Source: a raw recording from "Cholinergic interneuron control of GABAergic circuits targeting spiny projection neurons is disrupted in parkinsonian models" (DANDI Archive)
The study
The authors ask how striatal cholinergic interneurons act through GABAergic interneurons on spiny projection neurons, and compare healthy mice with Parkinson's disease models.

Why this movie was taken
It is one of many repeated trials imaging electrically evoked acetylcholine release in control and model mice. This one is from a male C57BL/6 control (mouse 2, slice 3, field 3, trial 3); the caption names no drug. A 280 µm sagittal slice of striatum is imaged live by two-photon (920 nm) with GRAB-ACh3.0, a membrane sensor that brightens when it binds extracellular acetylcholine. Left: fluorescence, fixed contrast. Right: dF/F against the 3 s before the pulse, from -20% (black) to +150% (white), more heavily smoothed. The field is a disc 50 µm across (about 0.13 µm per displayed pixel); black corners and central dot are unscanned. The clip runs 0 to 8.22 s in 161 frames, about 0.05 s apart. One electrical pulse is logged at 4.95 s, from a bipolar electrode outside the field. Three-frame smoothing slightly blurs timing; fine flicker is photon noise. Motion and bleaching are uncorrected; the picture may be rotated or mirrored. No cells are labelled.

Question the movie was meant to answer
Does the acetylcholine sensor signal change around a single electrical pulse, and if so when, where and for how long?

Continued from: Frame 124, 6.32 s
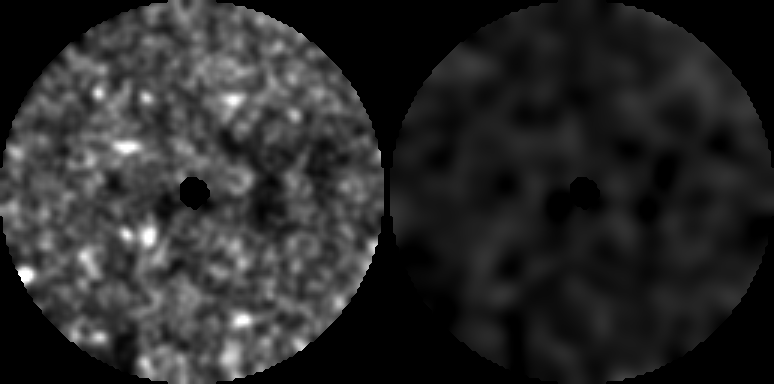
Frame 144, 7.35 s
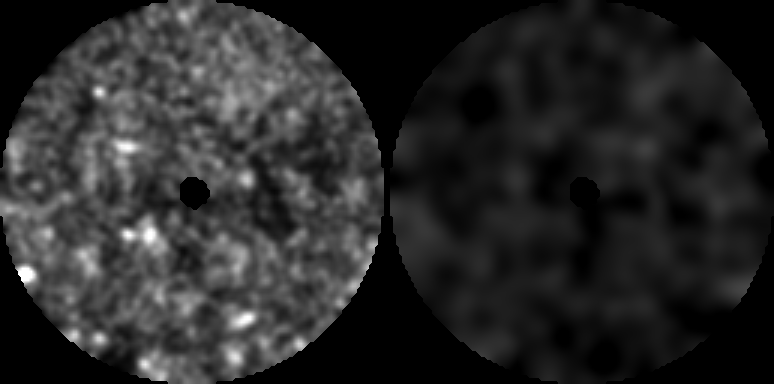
The striatal neuropil stays at rest through 2.4 s after the pulse, with no shared acetylcholine rise or fall. The evoked acetylcholine was cleared well over a second earlier, and nothing later builds on it. Average dF/F lies about 3-4% below its reference, roughly 2% below the level just before the pulse. That small difference continues the slow run-down seen before stimulation, so it looks like bleaching and not a lasting drop in cholinergic tone, although the movie cannot fully separate them.

A soft rise between the central dot and the sensor-poor gaps at 6.99 s is the most release-like change. It has shifted and changed shape by 7.19 s, and part of that area is dark by 7.35 s. Bound sensor should instead fade gradually in place, as it did after the pulse, so this is poor evidence for spontaneous release.

The elongated gap looks sharper at 6.83 s and again at 7.19-7.35 s, and two bright spots in the mesh fade while the main ones hold. Noise is likelier than local unbinding.

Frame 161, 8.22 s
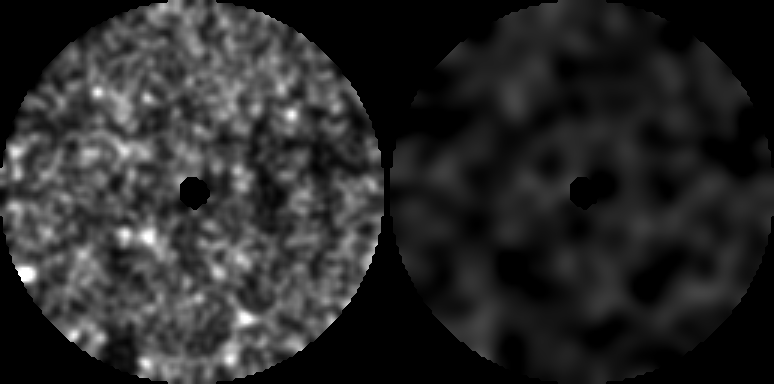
The striatal neuropil ends the recording at rest, 3.3 s after the pulse, with no further acetylcholine rise, fall or late rebound. A small dF/F rise near the central dot at 7.91-8.07 s is gone by 8.22 s. The dark patch beside the dot at 8.07 s has shrunk by then, and neither change spreads. The coarser mottling at 8.22 s probably reflects fewer frames to average at the end of the clip, not scattered release and pauses. The brightest spots keep their places, so the tissue has not drifted far, and the slow run-down has cost about 10% of the fluorescence over the whole recording.

For this trial, then, one pulse evoked one brief acetylcholine transient: onset within a frame of the pulse, a peak of about 18% at 5.03 s, half gone within about 0.26 s and back at rest by about 5.7 s. It covered most of the field unevenly, about 24% in the stronger half against 10% in most of the other. Limited axon recruitment, low release probability or a large share of light from sensor-free material could each keep it small; a stronger pulse or applied acetylcholine would help separate these. One trial cannot set the level for control striatum.

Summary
Striatal cholinergic interneurons, sparse cells with dense axons, release acetylcholine that acts on nicotinic and muscarinic receptors until acetylcholinesterase breaks it down. GRAB-ACh3.0 reports acetylcholine reaching sensor-bearing membrane, not firing itself. From 0 to 4.88 s the unstimulated neuropil formed a stable mesh around sensor-poor gaps. Its fluorescence ran down by about 10%, probably through bleaching, with no shared rise and decay, so any spontaneous release was too small or scattered to resolve. The pulse at 4.95 s evoked a clear acetylcholine transient: about 15% above the level just before the pulse at 4.98 s, about 18% at its peak at 5.03 s, 12% at 5.14 s and 7% at 5.29 s. It rejoined the slow run-down line by about 5.7 s. From there to 8.22 s the neuropil showed no second rise, pause-like fall or rebound. The brief local changes outside the transient fit photon noise, strongest where sensor is scarce.

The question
Yes, the sensor signal changes. When: it begins within one frame (0.05 s) of the pulse, as finely as the smoothing allows, and peaks about 0.1 s after it. For how long: it halves in about 0.26 s and is gone about 0.7 s after the pulse. Where: over most of the field but unevenly, with a peak of about 24% in the half containing the curved patch of 4.93 s, about 26% beyond the sensor-poor gaps, about 10% in most of the opposite half, and little in the gaps. The frames from 4.93 to 5.60 s are the key evidence, judged against 4.68 s and 5.91 s. The peak is about twenty times the field's flicker of about 0.8%. The movie cannot tell whether axons were driven directly or through other inputs, nor why the response is modest. A single trial does not describe control striatum.

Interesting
First, the response is small. A single pulse raised the signal by about 17% in another field of this slice, but by about 80-95% in one trial from each of two other control mice. Because the neighbouring field is equally weak, I suspect, with moderate confidence, a cause shared by the slice, such as electrode position or low sensor expression. Stepping the pulse strength and applying saturating acetylcholine in the same field would separate these.

Second, the transient is uneven, and the stronger half stays about twice as high as most of the other half through the decay. I am fairly confident that this is real, because regional flicker is only about 1%. It could reflect where cholinergic axons were recruited or where sensor is dense. Averaging aligned trials, moving the electrode and mapping the response to applied acetylcholine would decide; tetrodotoxin should abolish the axon-driven part.

Third, the brightest spots and the sensor-poor gaps rise less than the mesh. The gaps are probably cell bodies, vessels or fibre bundles, and the spots could be autofluorescent material or internalised sensor. I have low to moderate confidence, since the brightest spots clip at the display's ceiling and the gaps are noisy. Spectral imaging, a depth stack with cell and vessel labels, and sensor-free slices would identify them.

